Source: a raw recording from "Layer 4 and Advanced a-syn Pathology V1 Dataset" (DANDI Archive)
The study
Alpha-synuclein preformed fibrils, which seed Lewy-like aggregates, were injected into mouse primary visual cortex (V1), and neuronal calcium was imaged there in vivo, 3-6 months later in layer 4 and 11-13 months later in another mouse line.

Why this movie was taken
It is one of many runs collected to follow V1 activity after injection. Live Scnn1a-Cre:GCaMP8s mouse 1152, 4 months after injection; the file does not say whether it received fibrils or was a control. Two-photon imaging of GCaMP8s, targeted mainly to layer 4 excitatory neurons; it brightens when they fire and does not label aggregates. Left: fluorescence, fixed contrast. Right: same field, dF/F above each pixel's 30th percentile in this clip, black 0% to white +134%; fine speckle is noise and embossed edges are tissue motion. The run is labelled DG, read as drifting gratings; stimulus times are not stored. Excerpt of raw frames 473-1072 of 1500 at 10 Hz, 4 averaged per frame (0.4 s apart), 0-59.6 s on the clip clock; rigidly aligned and smoothed, so brief events are blurred. Bleaching not corrected. Depth and scale not stated; the view may be rotated or mirrored.

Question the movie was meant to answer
Which labelled cells in this V1 field change calcium during the visual stimulation run, when, where, and how much together?

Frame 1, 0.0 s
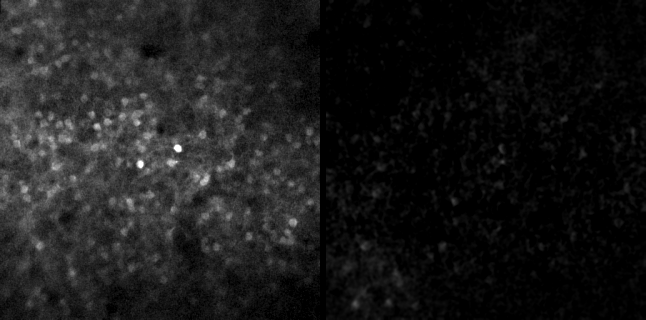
These are layer 4 excitatory neurons of V1, the main cortical stage receiving visual input from the thalamus. Their small, closely packed somata sit in a diffuse haze of labelled dendrites and axons, and the dark gaps are probably blood vessels or poorly labelled tissue. When such a cell fires, calcium enters through voltage-gated channels and binds GCaMP8s, which brightens quickly and fades as calcium is cleared. In healthy mouse V1, gratings drive subsets of neurons according to receptive field and preferred direction, while recurrent excitation, inhibition and arousal shape how many cells join in. Alpha-synuclein fibrils can seed misfolding of the native presynaptic protein and might disturb this balance; this run samples that activity, but the mouse's treatment is unknown and aggregates are unlabelled.

At this moment the network is mostly quiet: few somata rise above their own baseline in the dF/F view. The exception is a weak, diffuse elevation in one corner, with a couple of brighter somata, suggesting modest local activity or the tail of an earlier response. Two neurons near the centre are very bright in raw fluorescence yet barely stand out in dF/F, so they are not strongly above their usual level; high indicator expression or chronically raised calcium could explain them.

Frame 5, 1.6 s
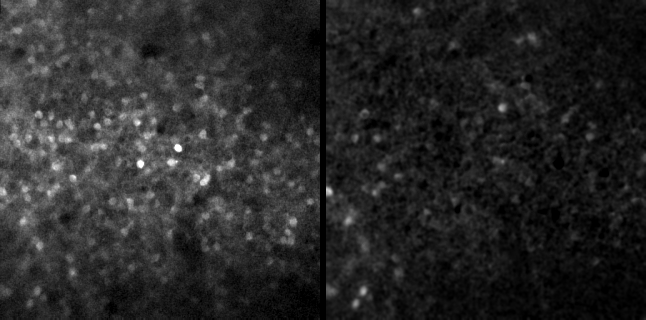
A sparse set of layer 4 neurons has become active, one after another rather than as a single volley. One soma on the side nearest the earlier active corner rises by 0.4 s, holds to 0.8 s and is fading by 1.6 s, like a short burst followed by calcium clearance. Neighbours toward that corner climb more gradually and stay bright, which suggests continued firing, while a cell above the field centre lights up only at 1.6 s. The corner cells have strengthened, so the earlier signal there was more likely a beginning than a tail.

Between 1.2 and 1.6 s the haze between somata also rises weakly across most of the field. This could be shared input to dendrites and axons, perhaps with arousal, but tissue motion at 1.2 s means a small shift in focus could contribute. The scattered, staggered somata would fit selective visual drive or spontaneous activity; without stimulus times, neither can be assigned.

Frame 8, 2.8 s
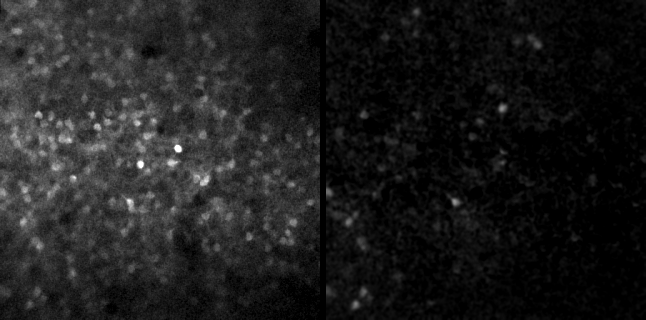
The network is settling while activity passes to a few other layer 4 neurons. A neuron just below the field centre rises at 2.0 s and stays bright through 2.8 s, with short processes visible beside its soma, so calcium has probably entered its proximal dendrites too, as back-propagating spikes can cause. Because its outline also changes in raw fluorescence, a slight focus shift may contribute. The cell above centre peaks near 2.0 s and declines slowly, and a neuron far to its side brightens briefly at 2.0 s, then dims. The corner cells and their neighbours weaken without returning fully to baseline, consistent with slowing firing and calcium clearance.

The haze between somata sinks by 2.8 s while these individual cells remain active. That favours a brief shared rise in dendrites and axons, or a passing focus change, over lasting network recruitment. Activity is still sparse and staggered, with no sign of a common volley.

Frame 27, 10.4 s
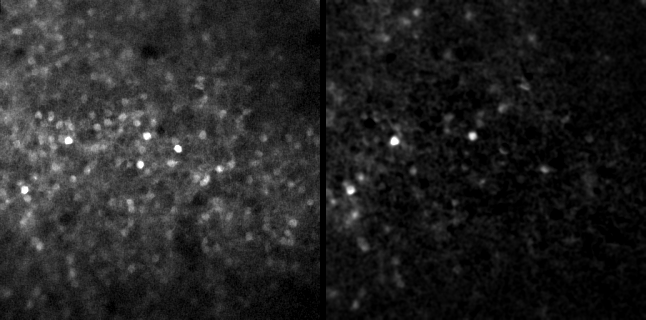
The layer 4 network first falls almost silent, then a small new group of neurons fires strongly. At 4.0-5.2 s most somata and the surrounding haze sit near or below baseline; less shared input to dendrites and axons could explain this, though a small focus shift could also lower the whole field. The haze partly returns by 6.4 s, as a neuron just above centre rises weakly, and both sink again by 7.6 s. At 8.0-8.4 s that neuron jumps together with a cluster near one edge, as the haze returns, so this onset is largely shared. The central neuron remains bright at 10.4 s. GCaMP8s signals usually fade much faster, halving in about 0.2 s in mouse brain (PMC10060165), so this cell probably keeps firing or bursts repeatedly.

A second neuron toward the side joins only at 9.2 s. It and one cluster cell strengthen by 10.4 s, while another cluster cell dims. These cells also brighten in raw fluorescence as compact somata, supporting real calcium entry. Their partly common onset suggests shared drive, perhaps visual or recurrent, but their later courses differ.

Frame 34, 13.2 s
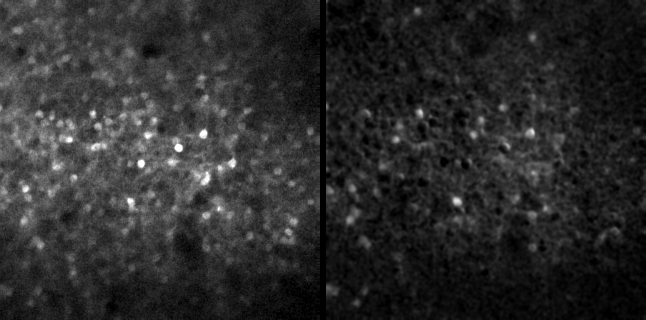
Activity is passing from the earlier small group to a broader, weaker set of layer 4 neurons. The neuron just above centre and the stronger one toward the side stay bright to 11.2 s while the surrounding haze is low, so their firing probably outlasts any shared input. Both are clearly dimmer by 12.0 s and stay lower through 13.2 s, consistent with slower firing and calcium clearance. The edge cluster weakens too.

The neuron below centre that was active at 2.0-2.8 s fires again, brightening from 11.6 s and strengthening through 13.2 s, so part of this set is re-engaged rather than new. Several cells above centre join by 12.4-12.8 s, and another, on the side away from the earlier group, brightens sharply at 13.2 s. This staggered recruitment, with haze returning around the active cells, could reflect a new visual stimulus, recurrent excitation or arousal.

Steady bright cells acquire paired light and dark edges from 12.0 s, so the tissue has moved; a focus shift may exaggerate both the fading and the haze, though the compact somata more likely report real calcium entry.

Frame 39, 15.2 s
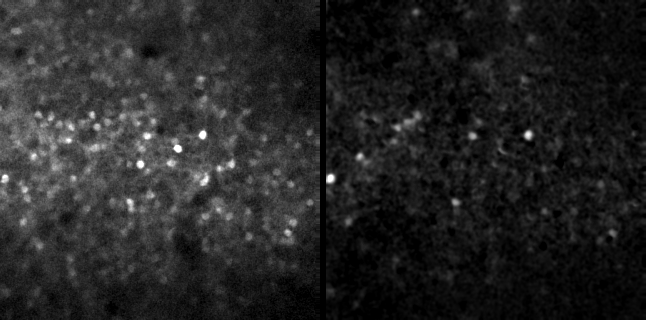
Activity is moving between layer 4 neurons again, with different cells at different phases. The neuron below centre peaks by about 13.6 s and then fades steadily, as expected if firing slows and calcium is cleared. A neuron above centre, already rising at 13.2 s, becomes the strongest cell by 14.0 s and stays bright to 14.8 s before easing, so it probably keeps firing. Nearer the centre, the neuron that had fired strongly from 8.0 s and then dimmed recovers to a second peak around 14.4 s, so the same cell is driven again within a few seconds. Most of the paired motion edges have gone while these compact somata persist, which strengthens the case for real calcium entry.

At 14.8 s a new set joins: a neuron at the field edge brightens abruptly and stays strong, another lights up nearby, and a short row of adjacent cells rises as the soma at its end dims. The row is already weakening at 15.2 s. Such local co-activation could reflect shared thalamic or recurrent input. The surrounding haze drops at 15.2 s while the edge cell stays bright, so its response is not simply the field-wide signal.

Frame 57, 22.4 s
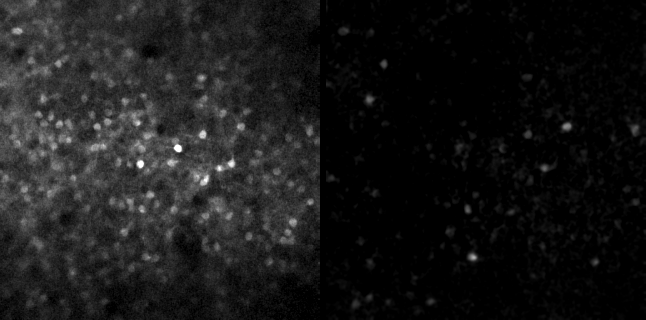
Layer 4 activity keeps changing hands, this time through a wider set of neurons. The edge cell, the cell above centre and the short row all fade by 17.6 s, as slower firing and calcium clearance would produce. By then a pair toward an upper corner, several cells below centre and a small group near the lower edge are active. At 18.8 s more neurons below centre join while the haze rises broadly, which suggests shared synaptic drive or arousal. Motion rims around the steady bright cells mean a focus shift could contribute.

The lower cells and haze then subside, but one of the upper-corner pair holds a plateau from about 17.6 to 20.8 s and is still visible at 22.4 s, so it probably keeps firing or bursts repeatedly. At 20.4 s, within a single 0.4 s step, a cell to the side of centre jumps from weak to intense, together with one at the far edge and another below them. The tissue moves at that moment, but these somata stay bright after it settles, so a shared burst is likely. They dim by 22.4 s. The haze is now very low, yet a lower neuron, moderately active at 18.4-18.8 s and faint at 20.0 s, has been bright again since 21.6 s: individual firing continues without field-wide elevation.

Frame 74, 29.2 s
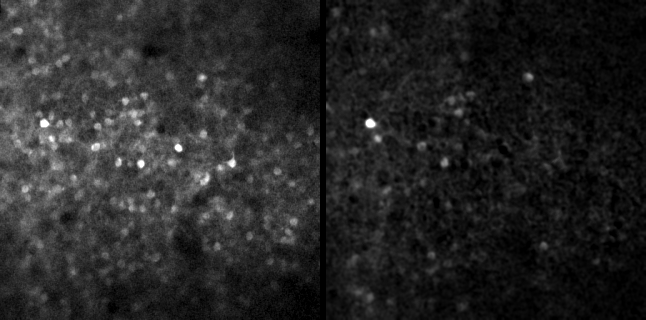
The layer 4 network falls almost silent again, then a new small group fires strongly on the side where activity began at the start of the clip. The lower neuron that was bright at 22.4 s holds to about 23.6 s and then fades, and from 24.0 to 26.0 s most somata and the haze are near or below baseline, as happened at 4.0-5.2 s. Reduced visual drive or lower arousal could produce such lulls. One neuron in the upper field remains modestly elevated from 23.6 s through to 29.2 s, probably through repeated firing.

By 28.0 s one side neuron has brightened sharply, and at 29.2 s it dominates the field while an adjacent soma joins. A cell above centre, active at 23.6 s, returns as part of a loose group, and a soma beside one of the steady bright cells strengthens. Their overlapping rise suggests partly shared thalamic or recurrent input. The haze climbs too, but motion rims around steady cells leave a focus shift possible; the compact, raw-bright side neuron is more secure.

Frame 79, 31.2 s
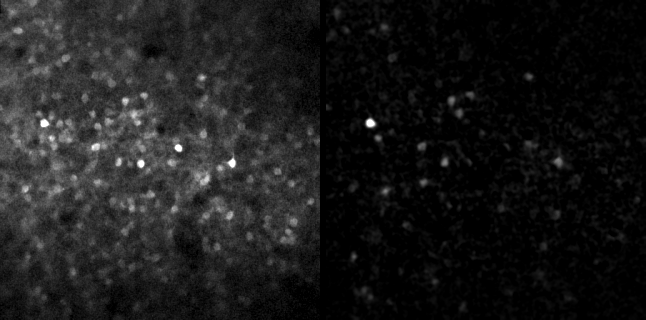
Layer 4 activity is narrowing to a sparse set of neurons that keep firing after the shared signal subsides. The dominant side neuron stays intensely bright throughout. Because GCaMP8s normally decays well within two seconds, this cell probably keeps spiking, though its signal is clipped at the top of the display, so a slow decline could be hidden. Its adjacent soma dims steadily, as does the neuron in the upper field, so the side pair's shared rise did not bring equal persistence.

The haze peaks near 29.6 s and is almost gone by 31.2 s, yet the loose group above centre and the soma beside a steady bright cell remain elevated. Two neurons below them, faint at 29.2 s, stay on and are stronger by 31.2 s, suggesting continuing selective recruitment, by visual or recurrent input. On the opposite side, a bright neuron with a visible process rises at 29.6-30.0 s; motion edges accompany its onset, but its compact soma outlasts them, making some real calcium entry likely.

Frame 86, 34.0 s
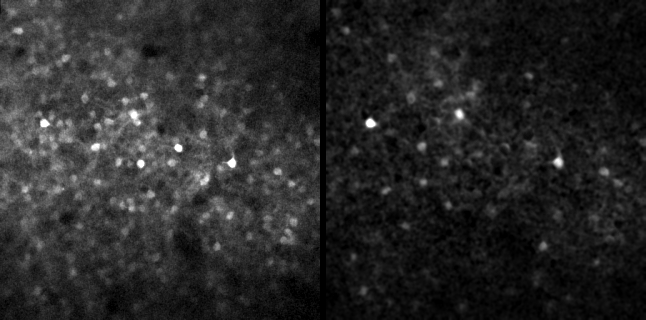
The layer 4 network dips into another brief lull, then a sparse, widely spaced set of neurons fires together. By 32.0 s the haze is almost gone and the loose group above centre has dimmed, while the dominant side neuron stays bright. By 32.8 s one member of that group has brightened sharply and keeps strengthening to 34.0 s, whereas its neighbours stay weak, so local recruitment is selective. Faint processes beside its soma suggest that calcium also rises in proximal dendrites.

The opposite-side neuron with the visible process flares again by 32.8 s and persists, with compact cells farther out that ease only slightly afterwards. This second rise strengthens the case that its earlier signal was real. The dominant side neuron weakens at 32.8-33.2 s and recovers by 34.0 s, which favours repeated bursts over steady firing.

The haze builds broadly by 34.0 s, after these somata have risen. Recurrent activity, shared input or arousal could produce this; steady bright cells show little rimming, so a focus shift seems less likely.

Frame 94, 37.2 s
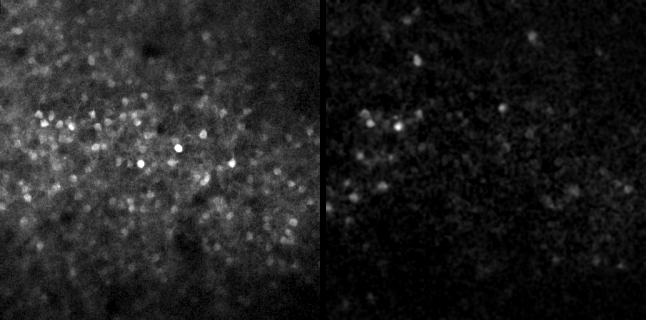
Layer 4 activity is handing over from the widely spaced trio to a local group around the side neuron that has dominated since 28.0 s. The cell above centre drops sharply between 34.4 and 35.2 s, leaving it no brighter than an adjacent soma, and the neuron with the visible process fades by about 36.0 s, as the haze also falls. The side neuron declines more gradually, and is only modestly elevated by 37.2 s. This spread-out decay suggests its firing tapers rather than stops abruptly.

As it wanes, neighbouring somata rise from 35.6 s. Most stay weak, but one strengthens until it is the brightest by 37.2 s. Cells lower on the same side join, as do a neuron in the upper field and another above centre from 36.0 s. Faint streaks at 35.6 s may be neurites or slight motion, but the compact somata outlast them. Shared thalamic or recurrent input could favour this neighbourhood, perhaps for a new stimulus; the haze is low again by 37.2 s, so recruitment remains selective.

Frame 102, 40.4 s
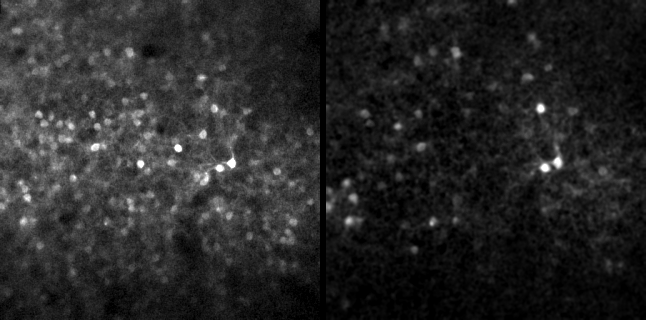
Layer 4 activity shifts from the side neighbourhood to a compact trio on the opposite side of the field. The brightest side soma fires on to about 38.8 s, then dims steadily, while a cell lower on that side rises by 38.4 s and stays bright, so this neighbourhood tapers unevenly.

On the opposite side, a soma with a visible process, probably the one active at 29.6 and 32.8 s, rises weakly at 38.4 s along with a cell above it. Both fade by 39.2 s as the haze nears its minimum, then surge by 40.0 s. A soma touching the first is barely elevated at 40.0 s but intensely bright at 40.4 s. This abrupt jump suggests a spike burst, and bright neurites beside the pair suggest calcium has entered proximal dendrites too. Shared thalamic or recurrent input could recruit such neighbours, though adjacency does not show that they are connected. Haze returns around the trio, probably including their own neurites, and weaker cells join elsewhere.

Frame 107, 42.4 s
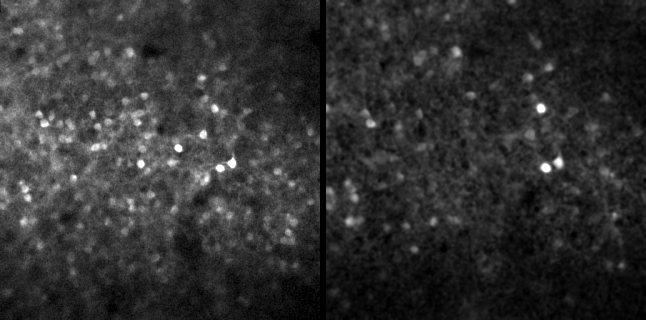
The layer 4 trio keeps firing for about two more seconds while the other active cells change around it. The upper soma and one of the touching pair stay near the display ceiling throughout. GCaMP8s would normally have faded by now, so these cells are probably still spiking, although clipping could hide a slow decline. The partner with the visible process eases by 42.0 s. The pair's neurites dim sooner than the somata, perhaps because thin dendrites clear calcium faster, but a focus change could also hide them.

Across the field, two weakly active neurons fade from 40.4 s onward, while the lower side group holds steady below the trio's level. A neighbouring pair there revives at 42.0 s, and at 42.4 s one member jumps: it is the same neuron that dominated the field from 28 s, now re-engaged.

The haze is lowest at 40.8-41.2 s and climbs broadly by 42.4 s, when more somata stand above it than at any earlier moment. The trio therefore does not need field-wide elevation. Shared input or arousal could produce the rise, but softened somata and a new streaky patch leave a focus shift possible.

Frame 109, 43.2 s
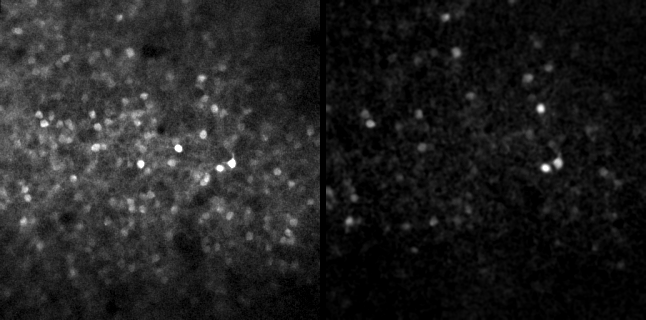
The shared signal collapses within 0.8 s, while a sparse set of layer 4 neurons stays active. The haze falls quickly through 42.8 s and is near its floor at 43.2 s. It takes with it the streaky patch and the diffuse glow beside the upper-field neuron, while that neuron's compact soma remains. A brief burst of shared input to dendrites and axons, or the focus returning, could explain this, and somata looking crisper at 43.2 s keep the focus explanation open.

The trio is still the most active group, but its upper soma and one of the touching pair have begun to dim, in raw fluorescence too. Their firing is probably slowing, with calcium clearance starting to win. The side cell that jumped at 42.4 s holds through 42.8 s, then eases, while lower cells on that side fade further. Meanwhile a neuron near the upper edge appears at 42.8 s and persists, and two weak cells between the side pair and the centre stand out more clearly, so selective recruitment continues as the haze falls.

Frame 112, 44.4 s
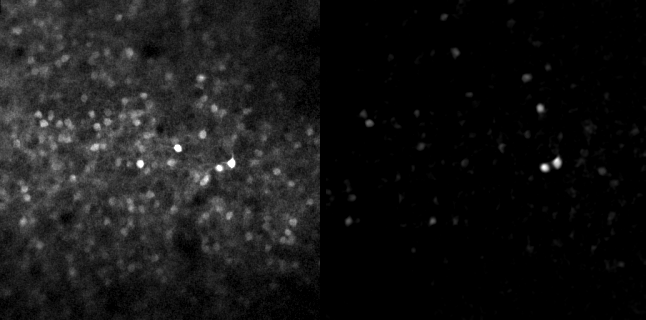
The layer 4 network sinks into another lull, with the touching pair of the trio the last strongly active cells. The haze fades through 43.6 s to below baseline almost everywhere by 44.4 s, probably because shared input to dendrites and axons, or arousal, has dropped. A focus change could add to this, although the somata stay in place and compact.

The trio's members now diverge. The upper soma dims steadily, as expected if its firing has slowed and calcium is being cleared. The touching pair instead brightens together at 44.0 s, while the surroundings darken, and both ease by 44.4 s. The two have probably fired again at nearly the same time, as shared input or mutual excitation could produce, though touching does not show that they are connected. Shared drive may have started the trio, but it does not set one common duration.

The side pair, the lower side cell and the upper-field neurons fade gradually, and no strong new group has replaced them.

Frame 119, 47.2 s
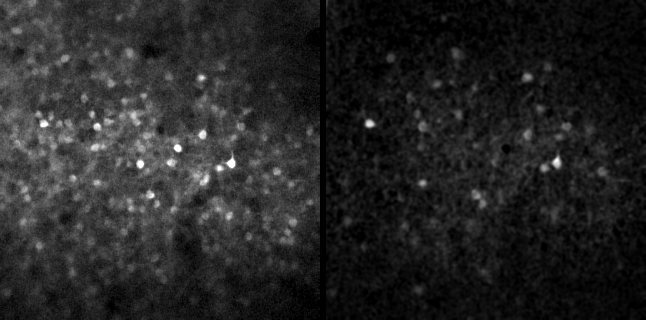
The layer 4 network bottoms out near 45.2 s, then a sparse set of neurons becomes active before the shared signal returns broadly. One member of the side pair, only weakly elevated during the lull, starts to rise at 45.6 s, is intensely bright by 46.4 s and holds to 47.2 s, probably through a new burst followed by continued spiking. This is again the neuron that dominated the field from 28 s, so a cell that led an earlier episode leads the recovery from this lull. A compact cell between it and the below-centre region and one above the trio also strengthen by 46.4 s.

The trio's touching pair fades to about 46.8 s with a small rebound on the way, as expected from tapering, irregular firing. At 47.2 s the partner with the visible process brightens again, its process included, while its neighbour keeps dimming, so the two are now driven differently. Two adjacent somata below centre appear at the same moment.

The haze flickers at 46.4 s and climbs most at 47.2 s. Shared input or arousal could produce this; a small displacement at 47.2 s leaves motion or focus possible for the second rise, but the field is still at 46.4 s. A steady bright neuron near centre stays dark in dF/F, so it does not share the relative rise.

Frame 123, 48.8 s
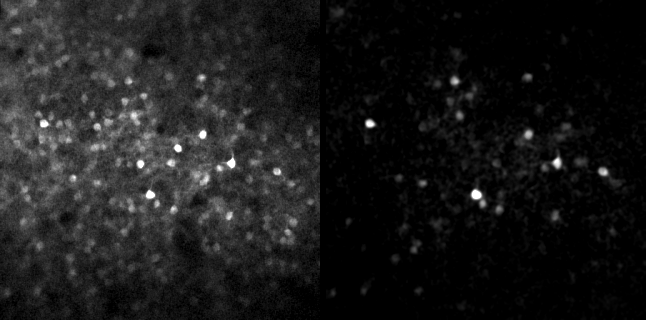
Layer 4 activity sharpens into a stronger, widely spaced set of neurons as the shared signal subsides. One of the two adjacent somata below centre jumps to the display ceiling at 47.6 s and stays there to 48.8 s, probably through sustained spiking. A faint neurite beside it at 48.0-48.4 s suggests calcium also entered a proximal dendrite. Its neighbour rises with it, peaks near 48.0 s and then dims, so the pair shares an onset but not a duration.

A cell between the trio's upper member and its touching pair flares at 47.6 s, stays high at 48.0 s and then eases. It is not part of the trio, whose upper member fades away nearby; it is the neuron that was strongest at 14.0-14.8 s, now firing again. The partner with the visible process remains bright while its neighbour fades further. By 48.0 s a neuron farther out and one above centre join and persist, while the distant side cell keeps firing.

The haze is strongest around these central cells at 47.6 s, when rims show motion, then falls to near baseline. Brief shared or recurrent input could have helped recruit them, but their firing outlasts it.

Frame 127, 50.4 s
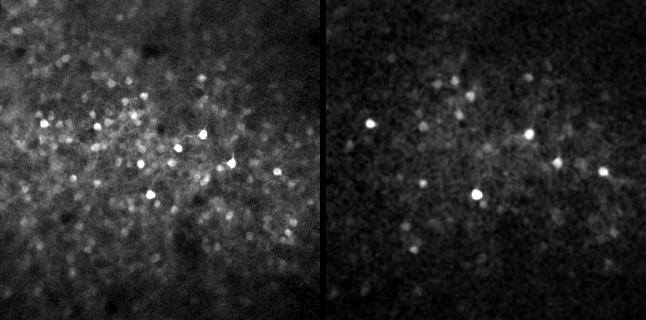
The layer 4 network settles for about a second, then several neurons that had been fading fire again together. Through 49.6 s the haze sits near its floor while the cell above centre, the distant side cell, the neuron farther out and the partner with the visible process all dim, as slowing firing and calcium clearance would produce. The neuron below centre stays at the display ceiling throughout, so it probably keeps spiking, while its adjacent soma fades. A cell to its side strengthens gradually against this trend.

The haze starts to return at 50.0 s and rises broadly by 50.4 s. In that last step the cell above the touching pair that flared at 47.6 s jumps again, with neurites lighting beside it, the side and outer cells recover, and a soma in the group above centre brightens. This near-simultaneous return across distant cells favours shared visual input, recurrent excitation or arousal. Compact somata and little rimming make motion a less likely cause. The partner with the visible process rises only modestly, and the trio's former upper member stays near baseline, so recruitment remains selective.

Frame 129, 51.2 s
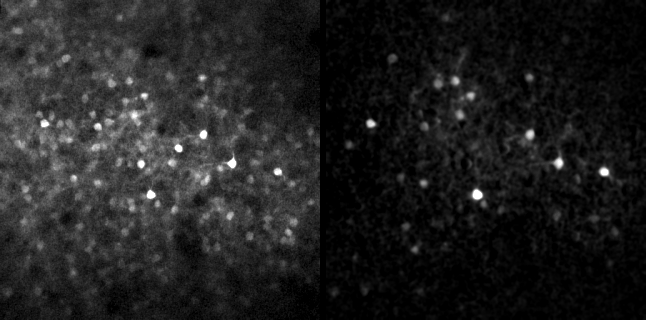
The shared rise proves brief: the haze drops through 50.8 s and is low by 51.2 s, while the recruited layer 4 neurons mostly keep their calcium signals. Their firing probably outlasts a short pulse of common input or arousal: GCaMP8s halves in about 0.2 s in mouse brain (PMC10060165), so decay alone would usually leave little after 0.8 s, unless the preceding burst was large.

The cell above the touching pair and the distant side cell ease, as slowing firing would produce. The partner with the visible process, which rose only modestly at the shared peak, holds its signal as the surrounding haze falls and so stands out more by 51.2 s, along with a thin neurite extending toward the centre. It has probably kept firing, with calcium entering that neurite too. The outer cell stays strong, and the neuron below centre remains at the display ceiling.

In the group above centre, one soma peaks at 50.8 s and fades as its neighbours strengthen, so its members are staggered. Rims around steady bright cells at 51.2 s show motion, so a focus shift may sharpen the neurites and deepen the haze's fall.

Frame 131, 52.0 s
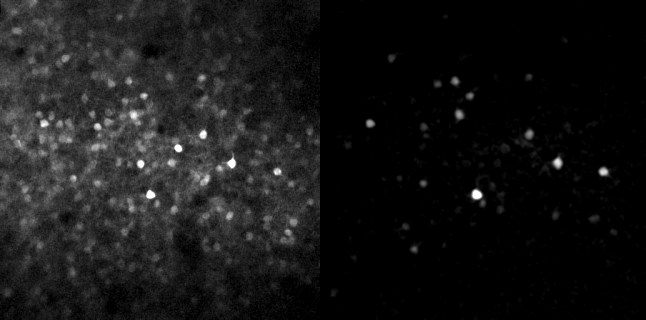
The layer 4 network slips into another lull, with most active neurons winding down and few new ones replacing them. The haze drops below baseline almost everywhere by 52.0 s, so shared input to dendrites and axons, or arousal, has probably ebbed. The motion rims have largely gone by then, which makes displacement alone a weaker explanation, though a focus change remains possible.

The cell above the touching pair and the distant side cell fade steadily, as slower firing and calcium clearance would produce. The partner with the visible process holds its somatic signal to 51.6 s, then eases, while its thin neurite toward the centre fades sooner, perhaps through faster clearance in a thin branch. The outer cell dims only slightly. In the group above centre, the soma nearest the centre strengthens at 51.6 s as its neighbours weaken, so its members remain staggered.

The neuron below centre stays clipped at the ceiling, now for over four seconds, which implies continued spiking independent of the shared signal.

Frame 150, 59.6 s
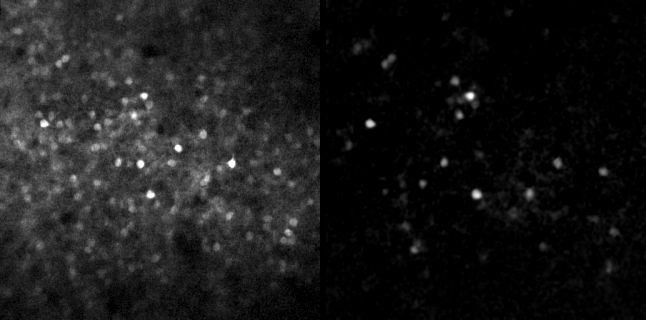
The layer 4 network leaves its lull through staggered local recruitment rather than one volley. The haze bottoms out at 52.4-52.8 s, but this lull is not silent: the neuron below centre, the outer cell, the partner with the visible process and part of the group above centre stay elevated. Three somata in that group are bright together by 54.4 s, with haze strongest around them and toward that side. Shared thalamic or recurrent input could engage this neighbourhood, but only one member stays intensely active to 59.6 s, so the responses again differ in duration.

At 56.0 s a touching pair toward the upper corner and a soma beside one of the steady bright cells join. One pair cell strengthens by 57.2 s, when the distant side cell fires strongly again, and both pair cells then fade. The partner with the visible process, nearly quiet at 55.2 s, also recovers. A soma to the side of the below-centre neuron builds up to 58.4 s amid local haze. The tissue is displaced only briefly, near 54.0 s, so motion explains little of this sequence.

The long-active neuron below centre is finally dimmer by 59.6 s, after more than nine seconds of strong signal, probably as its spiking tapers. The clip therefore ends with sparse, overlapping activity; its stimulus dependence and any fibril effect remain unresolved.

